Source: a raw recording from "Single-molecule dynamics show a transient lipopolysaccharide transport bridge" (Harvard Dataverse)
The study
The authors label one subunit at a time (LptA, B, C, D or E) of the machine that carries lipopolysaccharide (LPS) from the inner to the outer membrane, and film single molecules in bacteria (live Escherichia coli, inferred). Other recordings change LptC or LptA-LptC by arabinose induction, or inhibit LpxC.

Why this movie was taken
It is one of many recordings of labelled subunits in untreated cells, taken at 0.1 s per frame for tracking. Yellow to white is LptD, the outer-membrane barrel (tag and dye unknown). Blue is cell bodies from one inverted phase-contrast still taken about 34 s earlier and repeated in every frame, so it cannot show change and may be offset. TIRF lights only the cell side next to the coverslip. No stimulus is recorded. The 150 frames cover 0 to 14.9 s, the start of a 60 s recording. The view is a 30.7 µm spot-rich crop, enlarged 2x to 0.080 µm per pixel, lightly smoothed, with static background subtracted and fixed contrast; the brightest objects saturate. There is no bleach or drift correction. Spots may vanish by bleaching, blinking or leaving the lit zone, and some may be dye on the glass. Brightness and spot counts are not comparable between movies.

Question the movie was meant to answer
Where do labelled LptD spots appear relative to the cells, how much does each move, if at all, and how long does it stay visible?

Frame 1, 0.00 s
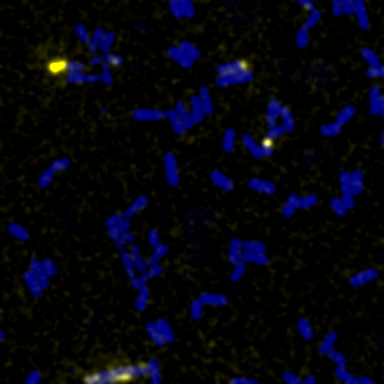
Each rod is probably a live E. coli cell, whose outer membrane needs a steady supply of lipopolysaccharide (LPS) to remain a barrier. From other work, LptB2FG in the inner membrane uses ATP to extract LPS and push it through LptC and a periplasmic bridge of LptA (PMC9972910). The bridge docks on the periplasmic domain of LptD, and the LptD barrel, plugged by the lipoprotein LptE, passes LPS into the outer leaflet. The recording asks how far individual LptD molecules wander. Outer-membrane barrels barely diffuse in their crowded, LPS-rich membrane, and LptD itself sits in clusters there (PMC11912417); docking to a bridge could restrain it further, but one frame cannot show motion.

At the start, detectable LptD is sparse: most cells show no distinct spot, which probably reflects sparse labelling and illumination of only the coverslip-facing side, since LptD is essential. Compact LptD signals sit where neighbouring cells meet and near the end of one cell in a side-by-side group, with a fainter one on a cell in another cluster and a still dimmer one on a cell at the field edge. One elongated cell, or end-to-end pair, carries patchy signal along its length, suggesting many labelled molecules. The saturated object just beyond a cell tip is over a micrometre long, too large for one molecule; it may be an aggregate, debris or a displaced cell.

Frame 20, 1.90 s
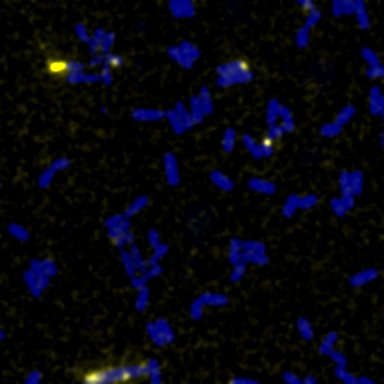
Over these 1.9 s the LptD in the compact signals stays where it is. The spot where neighbouring cells meet, the one near the cell end in the side-by-side group and the fainter one in the other cluster all persist, with no displacement clearly above about 0.1 µm. A protein diffusing at 0.1 µm²/s, close to the 0.13 µm²/s measured for the inner-membrane protein TatA (PMC4276291), would wander roughly 0.9 µm in that time. These LptD molecules are therefore either slow or held, as expected for a barrel in packed, LPS-rich outer membrane. Docking to an LptA bridge could add restraint, but this recording alone cannot separate the two, and dye stuck to glass would also stay still.

Other label is less settled. Haze and brief patches lie roughly 1 µm or more from the steady spot within the side-by-side group, and short flashes appear in the rod next to the fainter spot. In the elongated cell a band near the middle keeps its place, while brighter patches nearer one end shift within fractions of a second. Blinking among many immobile labels could do this; so could label moving freely, perhaps in a damaged cell. The saturated object stays put, consistent with an aggregate or a heavily stained cell.

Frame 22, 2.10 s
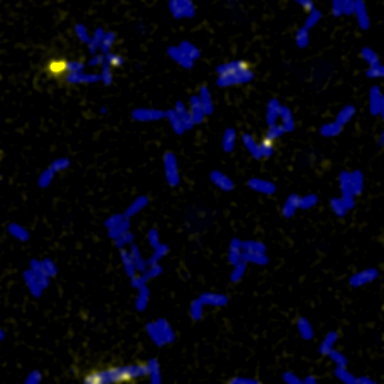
The compact LptD signals hold their positions over this 0.2 s: the spot where neighbouring cells meet, the one near the cell end in the side-by-side group and the fainter one in the other cluster. This adds little to the case for restraint, because even a protein diffusing at 0.1 µm²/s would move only about 0.3 µm in this time. Their continued visibility shows only that these labels have not yet bleached.

In the elongated cell, the patches at one end and near the middle stay in place while their relative brightness changes. Over this interval, that fits fluctuating emission from many slow or fixed labels better than a bulk flow of LptD along the cell, though exchange of mobile label remains possible. The saturated object stays put but its outline alters slightly, perhaps because several emitters fluctuate within it or because it rocks; clipping hides which.

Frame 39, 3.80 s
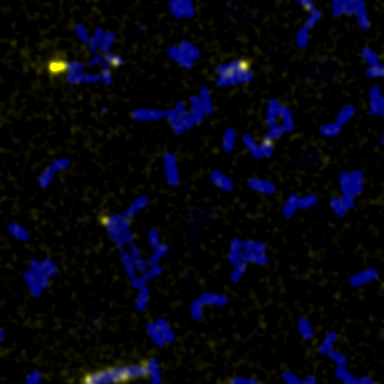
A labelled object outside the cell bodies moves through the medium and reaches the edge of the large branched cluster. It is barely detectable at 3.10 s and clear at 3.20 s, covers about 1.0 µm by 3.50 s, fades, then is about 0.4 µm farther on and much brighter at 3.70 and 3.80 s, probably because it sinks deeper into the thin lit zone at the glass. That is much faster than the steady LptD spots. It travels across apparently cell-free space, so it is probably not LptD diffusing in a cell's outer membrane. A lone soluble protein would usually move too fast to stay compact for 0.1 s, so a shed membrane vesicle, fragment or aggregate is more likely. Its stop beside the cell could be contact or chance.

The three compact LptD signals keep their positions. The one where cells meet dims while the one in the side-by-side group ends brighter, but neither has moved, so emission fluctuates around anchored or very slow molecules. In the side-by-side group a second patch flares at 2.50 s about 1.3 µm from the steady spot and fades within a few tenths of a second, so some label there is transient: blinking, or moving through the lit zone.

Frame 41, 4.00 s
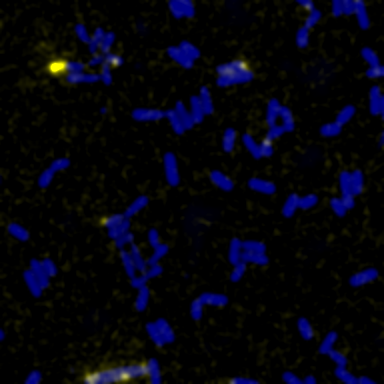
The labelled object that reached the edge of the branched cluster has now nearly stopped. It shifts by no more than about 0.1–0.2 µm over this 0.2 s, whereas its earlier pace of about 1.0 µm in 0.3 s would probably have carried it several tenths of a micrometre further. This modestly strengthens the idea that it has touched the cell surface or the glass, although so short a pause could still be chance. It also dims, perhaps by lifting out of the lit zone or losing some fluorescence, so stable attachment is not shown.

The LptD signal at the cell end in the side-by-side group drops sharply by 3.90 s and stays weaker at 4.00 s, but remains in place. Bleaching or blinking of one label among several would explain a partial loss without movement. The other two compact LptD signals also stay put, still consistent with restrained molecules.

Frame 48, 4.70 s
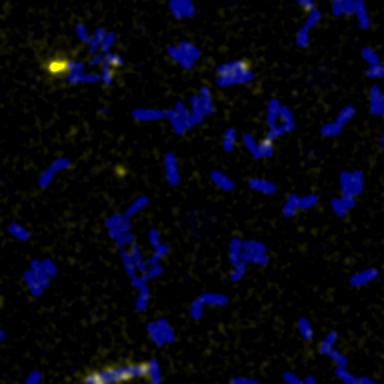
The labelled object at the edge of the branched cluster did not stay visible: it is much fainter at 4.10 s and absent from 4.20 s onward. Any contact with the cell was therefore brief, or its dye bleached; the disappearance alone cannot separate loss from the thin lit zone from loss of fluorescence.

Another weak object now appears in open medium, about 4 µm away. It ends about 1 µm from its start between 4.20 and 4.40 s, moves only 0.3–0.4 µm by 4.50 s, almost vanishes at 4.60 s, then is compact again at 4.70 s, about 0.9 µm back and within 0.3 µm of where it first appeared. If this is one particle, such reversal fits Brownian motion in and out of the lit layer better than steady flow, as expected of a small vesicle or aggregate. The distance makes it probably not the departed object.

The three compact LptD signals hold their places. The one in the side-by-side group brightens by 4.50 s and weakens again, so blinking now explains part of its earlier drop better than permanent bleaching.

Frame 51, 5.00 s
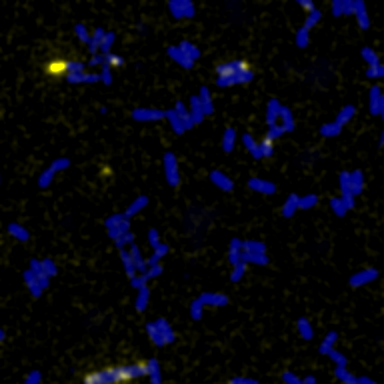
The labelled object in open medium keeps wandering while the cell-associated LptD stays in place. The object moves about 1.1 µm over 0.3 s, in steps of roughly 0.2, 0.4 and 0.5 µm, all in much the same direction. It becomes faint and smeared at 4.90 s, then compact again at 5.00 s, as expected if it moved during the exposure and changed height in the lit layer. Three aligned steps do not exclude Brownian motion and give only a rough mobility of 0.4 µm²/s. A free 100 nm vesicle in water should diffuse about ten times faster, so this is probably a larger aggregate or fragment, or a small one slowed by the nearby glass or a gel.

The three compact LptD signals show no clear displacement, and the one at the cell end in the side-by-side group stays rather dim with only small fluctuations. This contrast supports slow or anchored labels, but not specifically docking to an LptA bridge.

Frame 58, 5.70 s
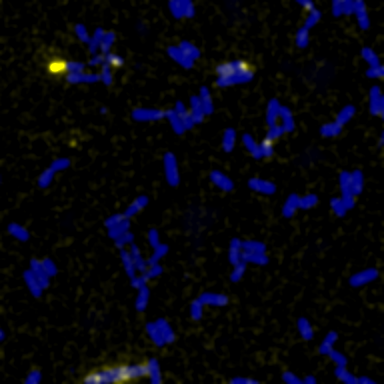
The labelled object in open medium is still wandering, and faster than I estimated before. If it is one particle, it moves about 1.1 µm by 5.10 s, smears into a faint patch about 2 µm away at 5.20 s, then slows to steps of up to about 0.5 µm from 5.40 s, ending about 3.4 µm from its start. These steps give very roughly 2 µm²/s, so my 0.4 µm²/s was too low and no longer favours a large aggregate: a freely diffusing vesicle about 200 nm across fits too, within the 20–250 nm reported for E. coli outer-membrane vesicles (PMC12113494). Its later slowing, near a short cell but not touching it, could be chance or drag close to the glass.

The three compact LptD signals again hold position. Elsewhere in the side-by-side group, a second signal appears about 1.9 µm from the stationary one at 5.10 s, peaks at 5.20 s, and dims into haze by 5.40 s about 0.6 µm from where it appeared. Its stepwise shift favours label moving along the cell over one fixed blinking site, although two neighbouring blinkers could mimic it. It fades well short of the steady spot, so transfer between sites is not shown.

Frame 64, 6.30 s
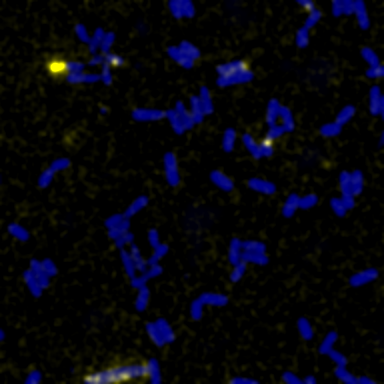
The object in open medium has slowed and now lingers 1–2 µm from the short cell instead of moving on. It jumps about 0.7 µm between 5.80 and 5.90 s, then takes steps of only about 0.1–0.3 µm, ending about 0.5 µm from where it was at 5.70 s. Those steps give roughly 0.3 µm²/s, well below the 2 µm²/s I estimated earlier. One particle could show both rates if its drag rises close to the glass, though chance or a different particle is possible. It alternates between compact and smeared, so it is still moving within exposures and not firmly attached. By contrast, a weak label lights up at 6.20 s in cell-free space near another cluster, at the place where one had shone for about the first 3 s. It is fixed, so it is probably dye or labelled material on the glass that blinks, and it shows that stillness alone does not prove membrane anchoring.

The three LptD signals remain in place. The one where cells meet brightens from 6.10 s while the one in the side-by-side group weakens. If each is the same label throughout, staying within about 0.2 µm for 6.3 s implies mobility no higher than about 0.001–0.002 µm²/s, which fits a crowded outer membrane, bridge docking or dye on glass.

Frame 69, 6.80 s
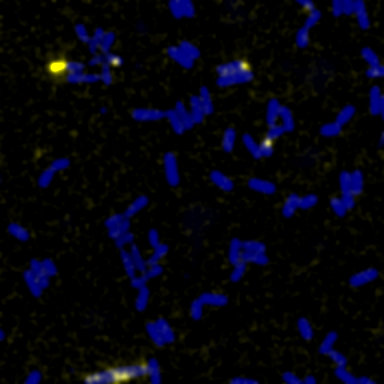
The mobile label in open medium can probably no longer be followed as one particle. It condenses from a smear into a compact spot about 0.7 µm closer to the short cell by 6.40 s, pauses for 0.1 s, then is lost from that place at 6.60 s. A weaker spot appears about 2.7 µm away and stays within about 0.1 µm through 6.80 s. One particle making that jump would need roughly 18 µm²/s, far above my earlier estimates, so this is probably a second particle entering the lit layer as the first leaves it or goes dark. Earlier rates that assumed one particle, including apparent slowing near the glass, are therefore less secure.

The three LptD signals stay put while their emission varies: the one near the cell end dims, then recovers by 6.80 s, again favouring reversible fluctuation. In the elongated cell, bright patches rearrange near the middle by about 0.5–0.9 µm, which blinking among fixed labels or true movement could produce.

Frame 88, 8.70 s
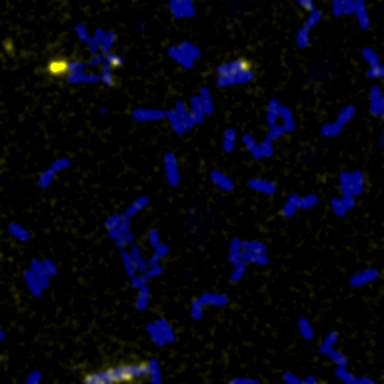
The LptD label where the cells meet goes dark after holding its position for more than 7 s. It is still bright at 7.70 s, falls by about three quarters at 7.80 s, and is absent from 7.90 through 8.70 s, with no visible escape path. A complete loss within about 0.2 s is what one dye does when it bleaches or enters a long dark state. LptD this slow would be unlikely to diffuse out of the lit zone so quickly, so release of LptD from a bridge is a weaker explanation; dye detaching is also possible. Its visible lifetime thus says more about the dye than about how long LptD stays bound.

The other two LptD signals stay put. The one near the cell end weakens, then by 8.50 s is brighter than at the start, so at least some of its label is not permanently bleached. In the small cluster beside the saturated object, brief flashes recur in the rod next to the steady spot, about 0.8 µm from it at 7.80 s and about 1.6 µm away at 8.70 s. Passing mobile label or several blinking sites could explain this; movement of LptD onto the steady site is not shown.

In the medium, the label near the short cell moves over 1 µm between 7.00 and 7.10 s and is gone by 7.50 s; another object appears at 8.10 s and then barely moves.

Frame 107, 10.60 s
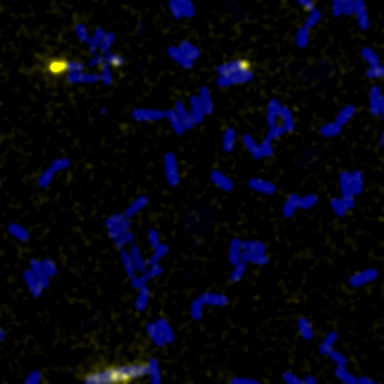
The compact LptD labels at the cell end in the side-by-side group, in the small cluster beside the saturated object and, more dimly, on a cell at the field edge have now held their places for 10.6 s. They share a slow shift of under 0.1 µm in the same direction, probably drift of the whole field; apart from that, each stays within about 0.1 µm. This lowers their rough mobility ceiling to about 0.0003 µm²/s, if each is the same label throughout. That fits barrels confined in crowded outer membrane, but bridge docking or dye on glass remain possible. A weak label also lights up in cell-free space from about 9.5 s and stays fixed, so stuck dye probably does occur here. The LptD label where cells met does not reappear, so bleaching gains ground over a brief dark state.

In the rod beside the small cluster's steady spot, a flash returns at 10.00 s about 0.9 µm from that spot and at 10.10 s about 1.6 µm away. Flashes so far are scattered over about a micrometre of this rod, so mobile label or several blinking sites fit better than one fixed site. In the elongated cell, a patch slides from about 1.6 to 2.7 µm along the cell between 9.6 and 10.6 s, past bands that stay fixed, so some label there probably moves. A separate object in the medium vanishes by 9.10 s.

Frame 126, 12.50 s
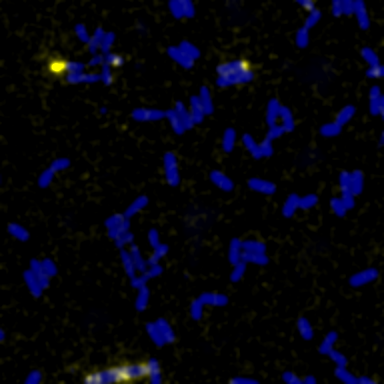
A dim LptD label in the cell pair at the far edge switches off and on again in place. It has glowed weakly since the start of the clip, is dark from 10.80 to 11.30 s, and returns at 11.40 s, brighter, within about 0.05 µm of the same spot. That is what a fixed molecule with a blinking dye would do, though a second label at that site is possible. Along the same pair, transient signals appear about 1.5 µm away at 11.60–11.80 s and about 0.7 µm away at 12.00–12.10 s, then vanish. They could be one mobile label passing by, but they do not found the spot, which was already there.

In the side-by-side group, a second signal flares at 11.90 s about 1.5 µm from the steady spot, shifting about 0.3 µm over 0.2 s. Flashes there have now spread over much of the cell, and those in the rod beside the small cluster's steady spot recur at 11.20 and 12.50 s, after earlier ones spread over about a micrometre. Moving label or many blinking sites fit better than one site each.

The two long-lived bright LptD signals stay within about 0.1 µm apart from shared drift, while the one where cells met stays dark. In the elongated cell, patches are visible at both ends and the middle by 12.50 s, so permanent bleaching cannot explain all of the earlier dimming at one end. From about 12.1 s the saturated object shrinks, as expected if part of its label bleaches.

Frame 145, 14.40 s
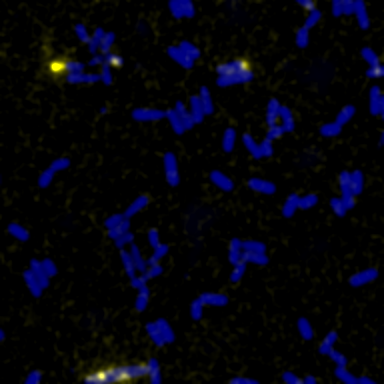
Label in the side-by-side group now spreads along a cell, so the steady LptD near its end is not alone. Haze appears by 13.10 s, a second bright patch lies about 0.6–0.7 µm from the steady spot from 13.40 to 13.80 s, patches extend about 1.5 µm along the cell at 14.00–14.20 s, and most have faded by 14.40 s. Such varied positions fit a mobile pool, perhaps misplaced protein or dye inside the cell, or several blinking labels. The elongated cell shows both behaviours: a band near its middle has stayed fixed since the start, while a bright patch appears between the middle and one end at 13.90 s and then dwells at one place through 14.40 s. Flashes also recur at 13.30 and 13.70 s in the rod beside the small cluster's steady spot.

The long-lived LptD signals at the cell end and in the small cluster still stay within about 0.1 µm apart from shared drift, now for 14.4 s. The blinking spot in the cell pair at the far edge also holds its place. Restraint of some LptD is therefore supported, but crowded membrane, bridge docking and, for an isolated spot, dye on glass remain unresolved; a fixed label seen in cell-free space goes dark by about 13.1 s. The saturated object keeps shrinking, so its label is probably partly bleaching.

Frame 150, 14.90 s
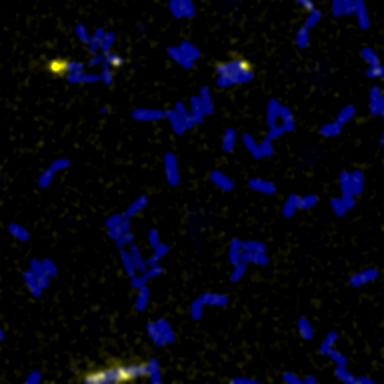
LptD at the two long-lived bright sites remains held to the end of this clip: apart from a shared field drift of under 0.1 µm, the signals at the cell end in the side-by-side group and in the small cluster beside the saturated object stay within about 0.1 µm of their starting places after 14.9 s. So does the dimmer spot on a cell at the field edge, visible throughout. The cell-end signal gains a patch along its cell at 14.50 s, weakens by 14.70 s and is compact and bright again at 14.90 s, so fluctuating or passing label is superimposed on a stationary source. The blinking spot in the cell pair also stays put.

In the elongated cell, emission peaks between the middle and one end at 14.50 s but near the middle, almost 2 µm away, by 14.80 s. This is probably not one label crossing the gap: the first patch dims where it sat, while a band that has marked the middle since the start flares. Independent blinking, or mobile label arriving at the middle from outside the lit zone, would do this. The cell ends nearly as bright as it began, so net bleaching there is small or replenished.

Some LptD therefore appears strongly restrained, but docking to an LptA bridge remains untested here. The long-lived signals outlast the clip, so their visible lifetimes are only lower limits.

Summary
From other work, LptB2FG uses ATP to push LPS through LptC and an LptA bridge to LptD-LptE, which inserts it into the outer leaflet (PMC9972910). This movie shows only LptD label, not LPS flow or bridges. At 0 s, most cells showed no distinct label, probably because labelling was sparse and only one side was lit. Compact LptD signals held position. The one where cells meet was still bright at 7.7 s and gone by 7.9 s, probably by bleaching. Those near a cell end in the side-by-side group, in the small cluster beside the saturated object and, dimly, on a cell at the field edge stayed in place through 14.9 s while their brightness fluctuated. A weak spot in a cell pair at the far edge, present from the start, went dark from 10.8 to 11.3 s and returned in place. Flashes came and went along the cells beside the steady signals, and in one heavily labelled elongated cell patches slid past fixed bands. Label in the medium moved far faster from 3.2 s. Together these suggest restrained LptD alongside a separate mobile or loose pool.

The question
The movie answers this partly. Distinct LptD signals lie near a cell end, at a cell contact, within a cluster and at the field edge, but the offset still makes exact placement uncertain. The persistent spots barely move: apart from a shared drift of under 0.1 µm, each stays within about 0.1 µm for 14.9 s, a rough mobility ceiling of 0.0002 µm²/s if each is the same label, against 0.13 µm²/s for the inner-membrane protein TatA (PMC4276291). In this movie roughly 70–80% of detected spots have a spot within 0.2 µm 1 s later, against about 10–15% in a companion LptC recording, so movement would probably have been detectable. The contact spot lasted about 7.8 s from the start of the clip; the long-lived ones outlast it, so 14.9 s is a minimum, and bleaching limits any lifetime. Immobile, clustered outer-membrane LptD (PMC11912417), bridge docking and dye on glass all fit. Fixed, blinking labels in cell-free space suggest that stuck label occurs here, and few spots were followed.

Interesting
1. Label outside cells moves micrometres within tenths of a second (3.2–3.8 and 4.2–5.7 s). Shed outer-membrane vesicles could carry LptD; aggregates or fragments also fit. Confidence is high for motion, low for identity. Test with a membrane dye, purified vesicles and dye-only controls.

2. One elongated cell carries much more label than most. Bands near its middle and ends stay fixed, while patches slide between them, for example from about 1.6 to 2.7 µm along the cell at 9.6–10.6 s. It may be damaged, with dye or misplaced protein inside, beside anchored LptD. Confidence is moderate for two pools; neighbouring labels blinking in turn could mimic sliding. Test with a viability dye, faster imaging and an untagged strain.

3. The cell-end LptD signal dims and recovers repeatedly, and patches flash along its cell throughout, shifting about 0.6 µm at 5.1–5.4 s and spreading at 13.4–14.2 s. It may hold several labels, perhaps an LptD-rich cluster, with mobile label passing by. Confidence is moderate for several emitters, low for a cluster. Test with bleaching-step counts, a second dye and a co-imaged outer-membrane barrel.

